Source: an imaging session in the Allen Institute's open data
# Fast gratings quiet three quarters of the inhibitory cells in a patch of mouse visual cortex

Cortical inhibition is usually expected to grow with sensory drive. In the upper layers of this mouse's primary visual cortex, most inhibitory neurons did the opposite. They were busier in front of an empty grey screen than during the average moving pattern. Compared with grey, slow, high-contrast stripes lowered the activity of 56% of them, and fast stripes lowered it in 75%. Only about one in ten was excited by fast stripes.

The quieting came in two forms. Under fast motion it was deep, and it began to lift as soon as the motion stopped. Under slow motion it was shallower and built up gradually. Both kinds left a trace that could still be detected five seconds later. The few cells that fast motion excited rose almost in step with the fall of the rest, which makes them suspects for silencing their neighbours.

## The cells and the experiment

Cortical inhibitory neurons, or interneurons, fall into a few families. Parvalbumin (PV) cells inhibit the cell bodies of excitatory neurons. Somatostatin (SST) cells inhibit their dendrites, and also most other interneurons. VIP cells mainly inhibit SST cells. Lamp5 cells dominate layer 1, and Sncg cells form a small fifth family. Because these families inhibit one another, a stimulus can move them in opposite directions.

In this male mouse, five and a half months old, the calcium indicator jGCaMP8s was targeted to all interneurons, without marking their families. Eight planes, 400 µm wide and 38 to 308 µm deep, were imaged about 11 times a second. They span layer 1 to roughly the bottom of layer 2/3, and held 374 cell bodies with clear signals once possible duplicates were set aside. Activity is given as percent change in fluorescence (ΔF/F), and differences as percentage points.

The mouse had no task. For 62 minutes it watched 1,092 drifting gratings in eight directions, each lasting two seconds and followed by one second of grey. In two blocks, contrast varied from 5 to 80% at a drift rate of 1 Hz. In two others, drift rate varied from 1 to 15 Hz (25 to 375 degrees per second) at 80% contrast. Below, "slow" means 1 Hz and "fast" means 4 to 15 Hz, both at 80% contrast. Six minutes of grey divided the session. On 28 blank trials the grating was left out, and "suppressed" or "driven" means reliably below or above those blanks, allowing for preceding activity and movement.

The mouse twitched its wheel often but ran for only 1% of the time. The logged stimulus times were 20 seconds earlier than the cells' responses, and all results use corrected times. The log only numbers the gratings, so each one's contrast, speed and direction is inferred from the usual order, which the responses fit.

## 1. Contrast suppresses, and speed suppresses further

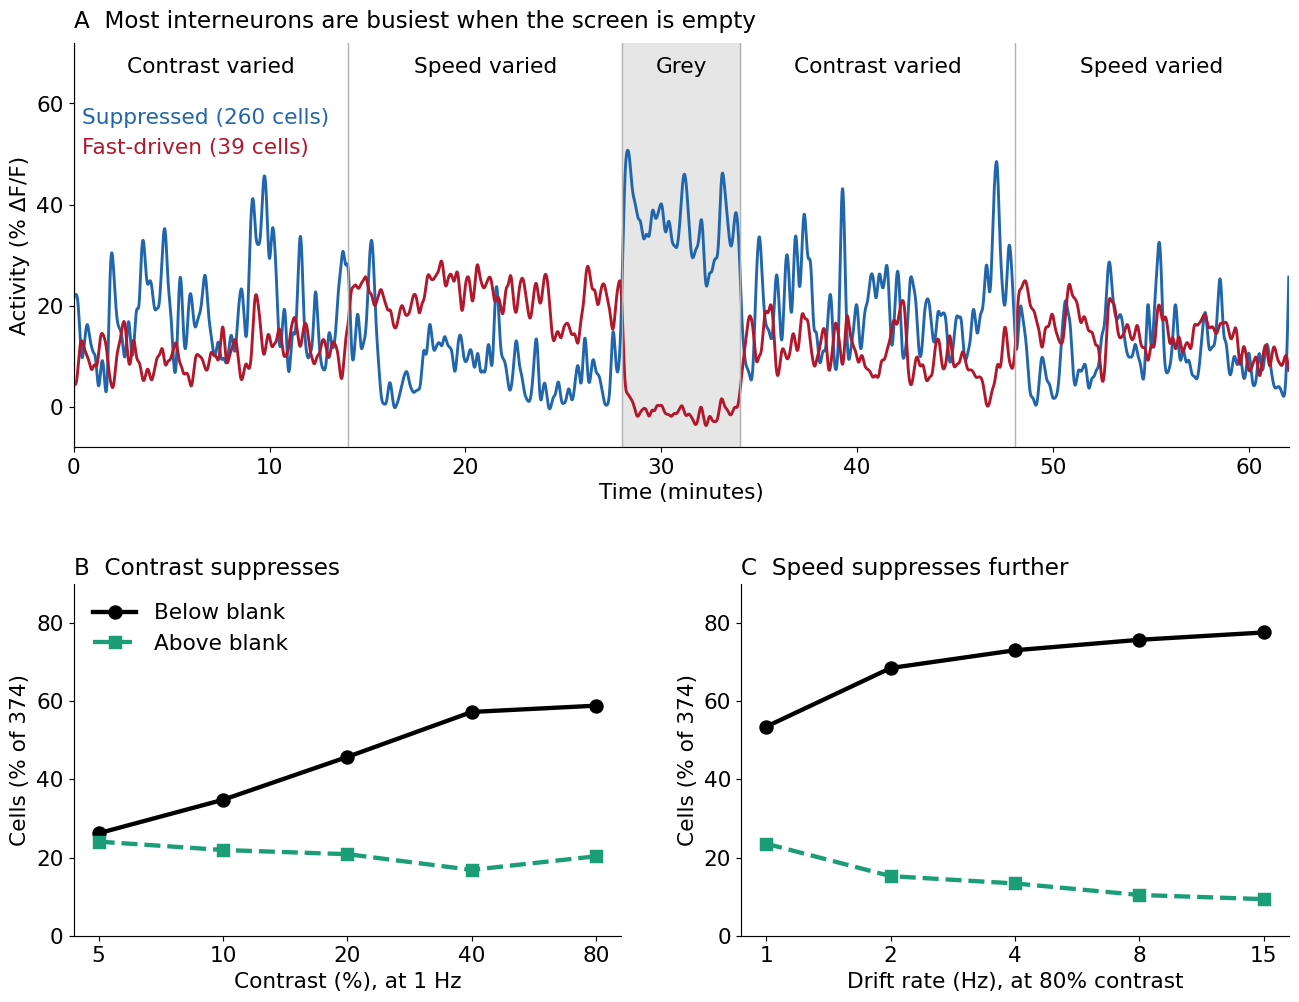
At 5% contrast, suppressed and driven cells were balanced, at 26% and 24%. At 80% contrast the split was 59% to 20% (panel B). Speed widened it to 68% and 15% at 2 Hz, and to 78% and 9% at 15 Hz (panel C). A single doubling of speed, from 1 to 2 Hz, cost the average cell 7 points, nearly as much as the 8 points lost over the whole sixteenfold range of contrast.

Slow gratings largely halted a climb that would have continued on grey. Measured from the moment before the grating, they lowered 40% of cells and raised 43%. Fast gratings lowered 82% by that measure.

The long grey period showed the suppression on a larger scale (panel A). There, 71% of cells were more active than during the average grating, and 41% were more active than during their own best grating. The main suppressed group averaged 36% ΔF/F on grey, about 20% in the contrast blocks and 8 to 11% in the speed blocks. Their high activity on blank trials is therefore not just a reaction to a missing stimulus.

Movement does not explain the suppression: fast gratings still suppressed 75% of cells on trials when the wheel was still. Nor does stray light from the surrounding mesh of axons and dendrites, the neuropil. The fraction was 88% with no neuropil subtracted, 70% with all of it subtracted, and 80% among the brightest cells. It lay between 57 and 93% at every depth.

Other work has shown that large, high-contrast gratings suppress VIP cells (Millman et al., 2020, eLife). With half-second gratings up to 60 degrees wide, Sncg cells are suppressed too, but the other families are mostly excited (Bugeon et al., 2022, Nature). VIP cells make up only about a fifth of layer 2/3 interneurons (Mesik et al., 2015, Frontiers in Neural Circuits). Unless labelling was very uneven, the suppression here must reach across families, probably including PV and layer 1 cells. That points to a change in the whole local network.

## 2. The driven minority divides by speed

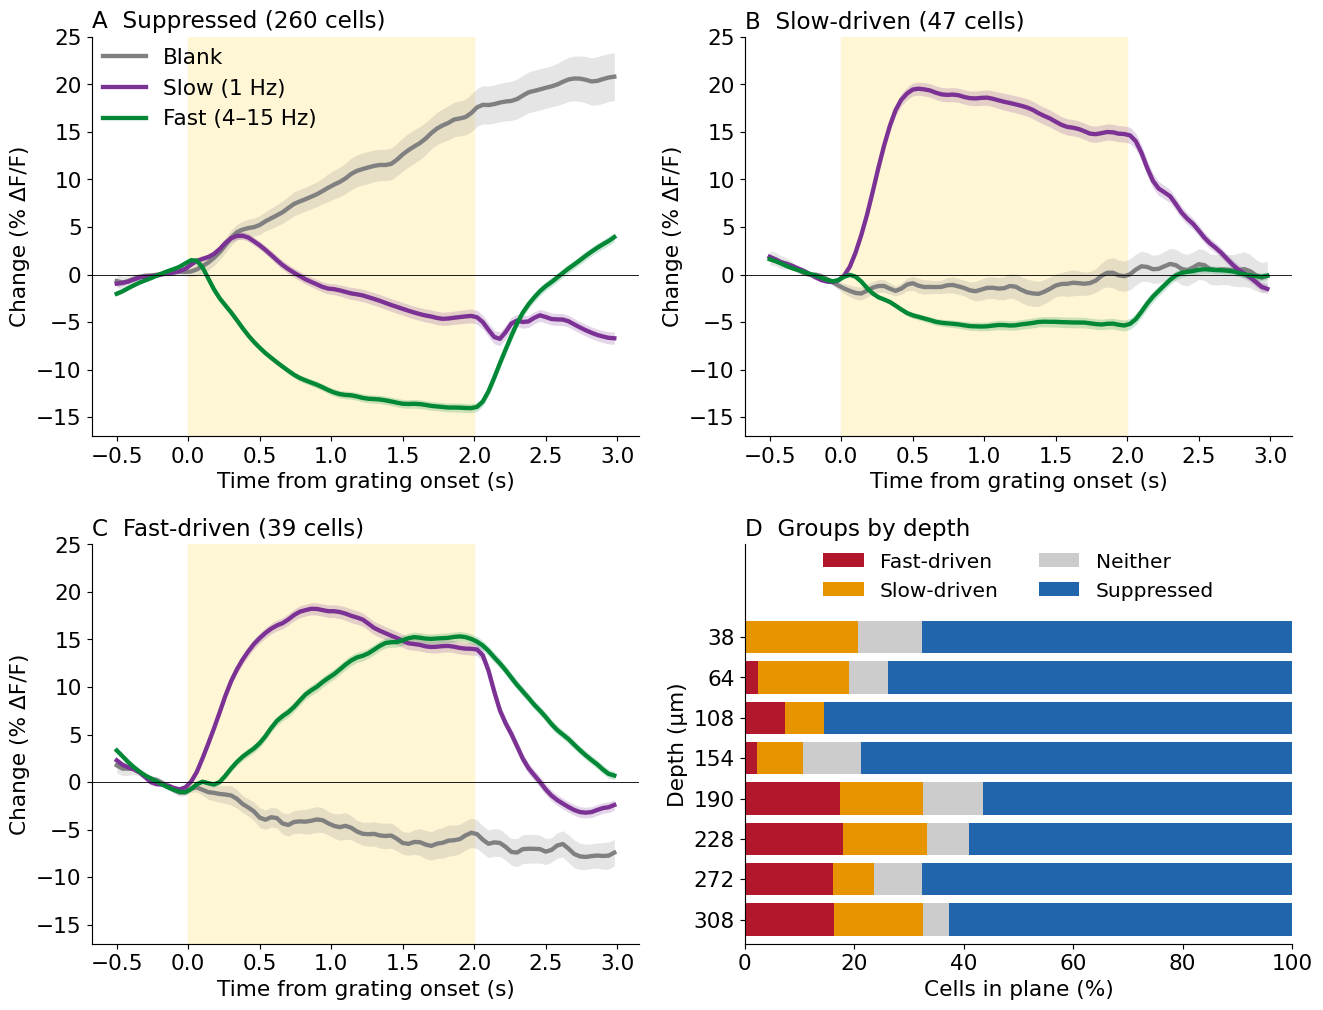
Three groups summarise the responses, though they shade into one another. The suppressed group, 260 cells, was lowered by fast gratings and not excited by slow ones. Another 47 were slow-driven: slow gratings excited them and fast ones did not. In 22 of these, fast gratings reversed the response into suppression. The 39 fast-driven cells were excited by fast gratings, and 35 of them by slow ones as well. The remaining 28 fitted no group. In the figure, yellow marks the grating and the bands are standard errors.

Slow-driven cells occurred at every depth. Fast-driven cells made up 3% of cells down to 154 µm and 17% from 190 µm downwards, with none in the top plane (panel D). They were at their quietest on grey: only one of the 39 was more active there than during gratings.

Their number is uncertain, because the neuropil dims during fast gratings and subtracting it can make a cell seem to brighten. Fourteen brightened with no subtraction at all. Ten of those lay in the deeper planes, too few to confirm the depth bias on their own.

SST cells are known to favour large, high-contrast stimuli (Millman et al., 2020; Bugeon et al., 2022), and are scarce in layer 1. It is a reasonable guess that many fast-driven cells are SST cells. The slow-driven cells may simply follow nearby excitatory neurons that prefer slow motion.

## 3. The fast-driven cells rise as the majority falls

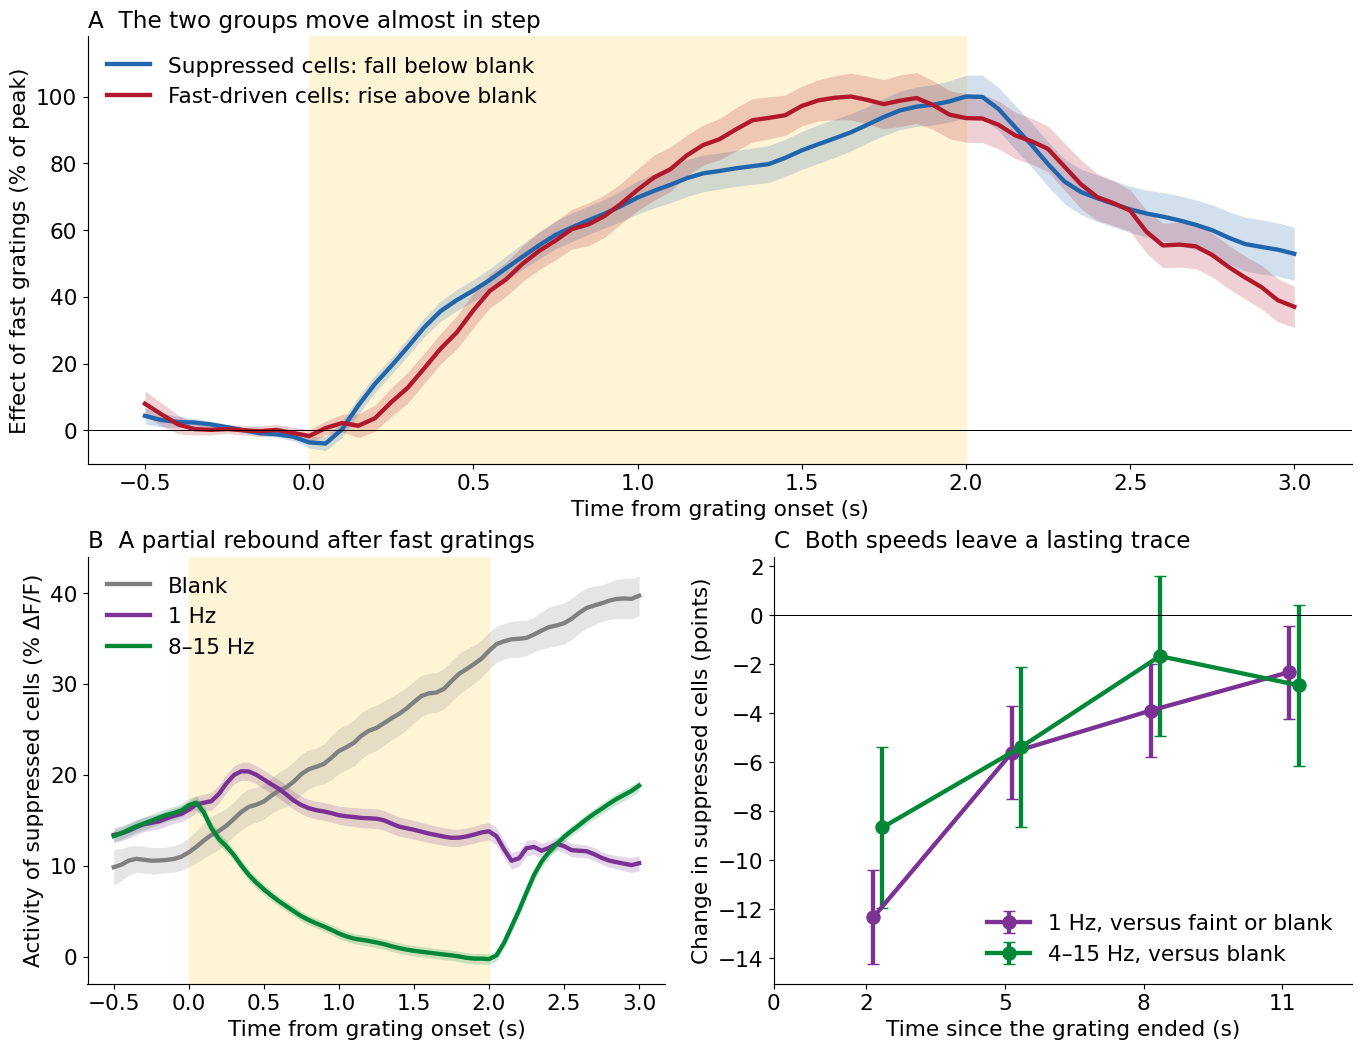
If fast-driven cells silenced the majority, the two groups should mirror each other, and broadly they do (panel A). Neither is at rest when a grating starts. The majority is still climbing back from the previous one, and the fast-driven cells are still falling. Measured against blank trials, which share these trends, the suppressed group completed half its fall in 0.62 seconds. The fast-driven cells completed half their rise in 0.65 seconds, too close to tell apart.

The majority may start about a tenth of a second sooner, but that is a single imaging frame, and the lead halves when all neuropil is subtracted. The two effects also faded together. One second after the grating, 54% of the suppression and 40% of the excitation remained.

The fast-driven cells responded sooner to slow motion. Under slow gratings they rose halfway in 0.28 seconds and levelled off by about one second, whereas under fast gratings they kept building for a second and a half. The 14 clearest examples showed this difference without any neuropil correction.

Single trials gave no clear sign of direct inhibition. On repeats of the same fast grating, stronger activity in fast-driven cells did not go with deeper suppression. The correlation between the groups was +0.24, or −0.07 with all neuropil subtracted, though shared arousal could hide a negative link.

Two mechanisms remain open. If the fast-driven cells are SST cells, they could inhibit the other families directly. Alternatively, fast gratings may withdraw excitation. In models of strongly recurrent cortex, enlarging a stimulus can reduce excitatory and inhibitory input together (Obeid and Miller, 2025, eNeuro). The rise of the fast-driven cells might then be a release from inhibition by the majority. Both are guesses. Calcium is too slow to show which group leads, excitatory cells were not recorded, and deeper interneurons could also be supplying inhibition.

## 4. Deep suppression rebounds sooner, but both speeds leave a trace

Within the speed blocks, gratings at 8 to 15 Hz pushed the suppressed group down to about 0% ΔF/F, while 1 Hz gratings left it at 14%. Less than a second after the grating ended, the order had reversed: 17% after the fast gratings and 11% after the slow one (panel B above). Both were still far below the 39% reached on blank trials. The crossover appeared in both halves of the session and on still trials. It was individually reliable in 108 of the 260 cells, or 64 with all neuropil subtracted, so it is not just a blend of two kinds of cell.

In the contrast blocks, a strong slow grating left a long trace (panel C, with 95% intervals). Compared with a faint grating or a blank, it lowered the group's activity by 12 points about two seconds after it ended, by 6 points at five seconds and by 4 points at eight. The effect was reliable in 91% of the group at two seconds and 75% at five. The contrast of the upcoming grating, which cannot have an effect, showed none.

Fast gratings left a lasting trace too, beneath their rebound. Relative to a blank, they lowered activity on the next trial by about 9 points, against 10 to 12 for gratings at 1 and 2 Hz. At five seconds, 5 points remained. Their much deeper suppression did not produce a larger aftereffect.

A sluggish calcium signal is an unlikely cause, since it would leave the largest trace after the deepest suppression. So is a general dimming by blood vessels, since five seconds after a strong slow grating the fast-driven cells were 4 points brighter. Two processes probably overlap. One follows the stimulus closely and grows with speed. The other accumulates with contrast and takes seconds to fade, as adaptation of the cells' excitatory inputs would. Either way, these interneurons carry a running record of roughly the last three gratings.

## 5. Faint gratings change the pattern of activity but not its total

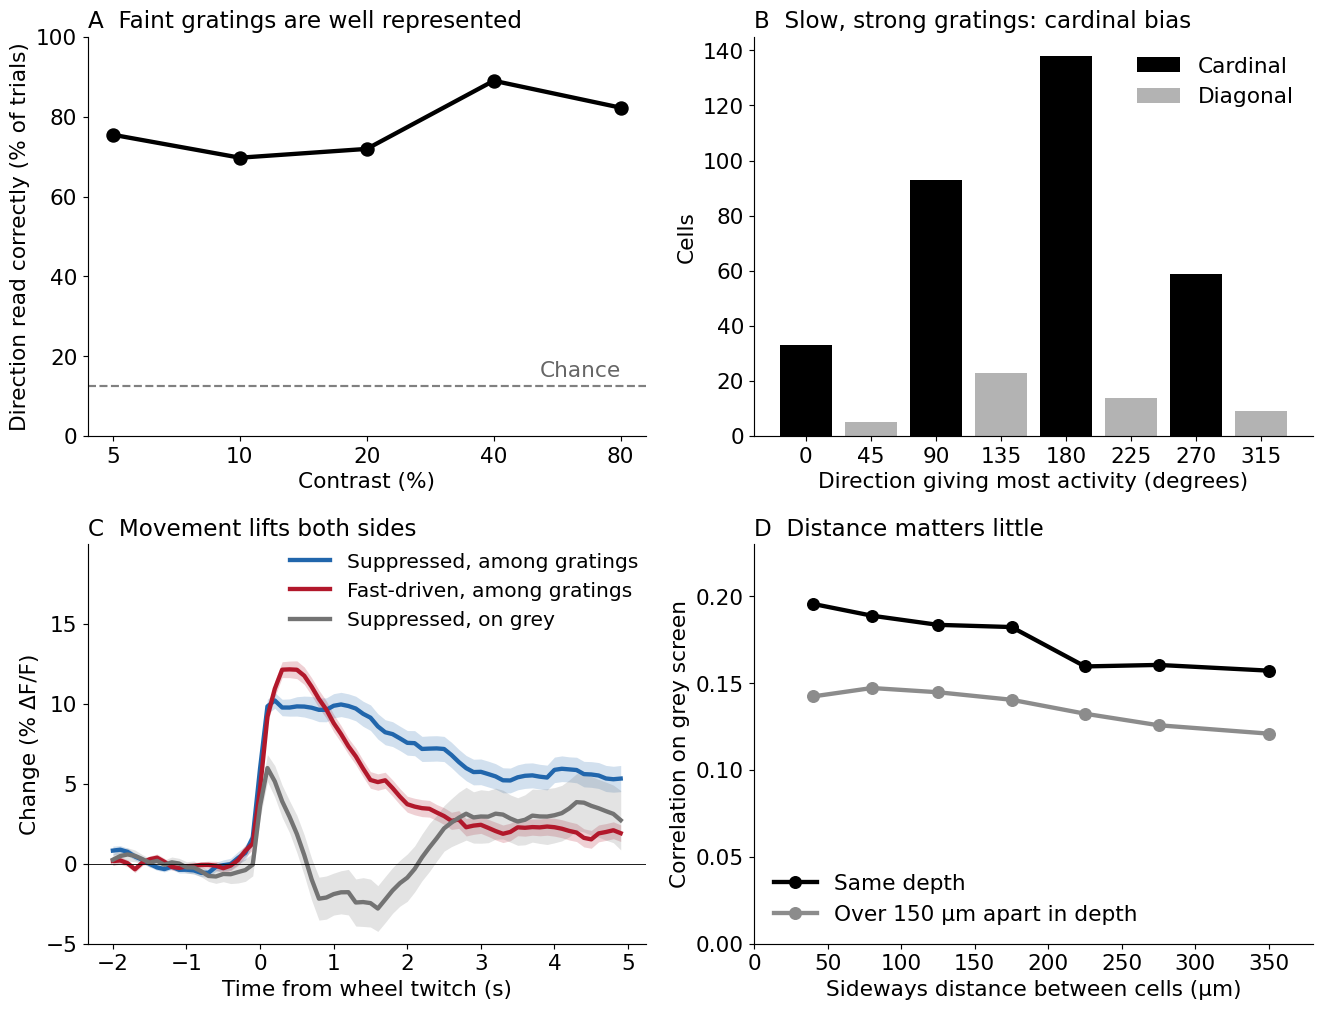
At 5% contrast, 77% of cells rose above their level just before the grating. That looks like a widespread response, but it is mostly recovery from the previous stimulus. The average cell rose 7.0 points during these gratings and 7.5 points when nothing was shown.

The cells nevertheless registered the faint stripes. Their combined pattern identified which of eight directions was shown on 75% of held-out trials, against 82% at the highest contrast and 12.5% by chance (panel A). A pattern learned in one half of the session still scored 52% in the other half. Even the suppressed group alone scored 74% at 5% contrast.

The cells also shared a bias. For slow, strong gratings, 86% were most active, or least suppressed, in one of the four cardinal directions: up, down, forward or backward (panel B). Chance is 50%, and shuffled trials reached this level only three times in a thousand. The share was 77% with all neuropil subtracted. It was 70% on still trials, which were too few to rule out chance by themselves. At 5 to 10% contrast it was 80%, with weaker statistical support. For fast gratings it was 58%, within the range of chance.

Interneurons pool input from many neighbours, so they could magnify the modest cardinal bias known among neurons in mouse visual cortex. The screen's edges or unmeasured eye movements might also contribute. The population did not favour front-to-back over back-to-front motion at low contrast, as VIP cells are reported to do. That response is weak in stationary mice (Millman et al., 2020), and this mouse hardly ran.

## 6. A twitch lifts cells that gratings pull apart

During the grating blocks, 202 wheel twitches followed a few seconds of stillness. They raised activity in 91% of cells and lowered it in 1%. Over the next two seconds the suppressed group gained 9 points and the fast-driven group 8 (panel C). The suppressed group's gain shrank over the session, from about 13 points in the first block to 5 in the last. During fast gratings it was about 6 points, a quarter of the 25 that those gratings took away. How a cell responded to fast gratings said almost nothing about how much it responded to a twitch (rank correlation near zero).

On grey, the outcome differed. Across 35 twitches, the suppressed group rose briefly and then dipped, with no net change. It split evenly, with 31% of its cells rising and 32% falling. Those twitches were smaller, but equally small ones among gratings still gave 6 to 7 points. The cells' higher starting level on grey could account for much of the difference.

Locomotion's effects on interneurons are known to depend on what is on the screen (Dipoppa et al., 2018, Neuron). Here the dependence seems to extend to mere fidgeting. A plausible mechanism is an arousal signal that restores the drive gratings have removed, and has less to add on grey. Brain motion may contribute to the first instant of the response, but is a poor explanation for a rise of one sign in nearly all cells that lasts for seconds.

## 7. Spontaneous activity keeps little of the visual opposition, and distance matters little

Across the different gratings, the suppressed and fast-driven groups were opposed, with a correlation of −0.68, partly because their responses define them. On grey they fluctuated together, at +0.65. Much of that positive value is shared with the neuropil, and it fell to +0.14 when all neuropil was subtracted. It did not become negative. The opposition is therefore brought about by the stimulus, with little sign of a standing seesaw between the two groups.

Individual pairs of cells had an average correlation of 0.15 on grey. Which pairs went together was stable between the two halves of the grey period (correlation 0.75). That pattern resembled the pairs' shared trial-to-trial fluctuations during gratings (0.44) more than their shared stimulus preferences (0.21, where shuffling gave at most about 0.05).

Correlation on grey fell only from 0.16 for cells within 100 µm sideways to 0.13 for cells more than 300 µm apart. Depth had a similarly small effect (panel D). Near neighbours were no more alike in stimulus preference than distant cells, at 0.37 against 0.40. Driven and suppressed cells are intermingled, and their common fluctuations probably come from inputs that cover the whole patch.

## 8. An hour of gratings leaves the responses intact

Visual responses depended strongly on the last few seconds but hardly changed between the two halves of the session. Measured from just before each grating, fast gratings lowered the suppressed group by 12.7 points in the first half and 13.5 in the second. They raised the fast-driven group by 14.0 and 13.7 points. Individual cells' responses correlated at 0.92 between halves, and 88% of cells fell into the same group both times.

The standing level of the fast-driven cells did decline, from 22% ΔF/F in the first speed block to 15% in the second. The images also dimmed by 5 to 14% over the session and the mouse fidgeted less, so this cannot be assigned to adaptation. The stable responses suggest that the suppression is a fixed property of the circuit on this timescale, and does not depend on the gratings being new.

## What this session can and cannot say

These are measurements from one patch of cortex in one mostly stationary mouse. The families of the cells are unknown, and a fall in calcium does not reveal whether a cell was inhibited or lost its excitation. Fewer active interneurons also need not mean less effective inhibition, since a few strongly connected cells could outweigh the rest.

What the session does show is that a grey screen is an active state for most of these interneurons, and that strong motion shifts activity to a small minority. If that minority silences the rest, switching it off should relieve the suppression. If fast gratings instead withdraw excitation, the suppression should survive, and neighbouring excitatory cells should fall quiet along with the majority.

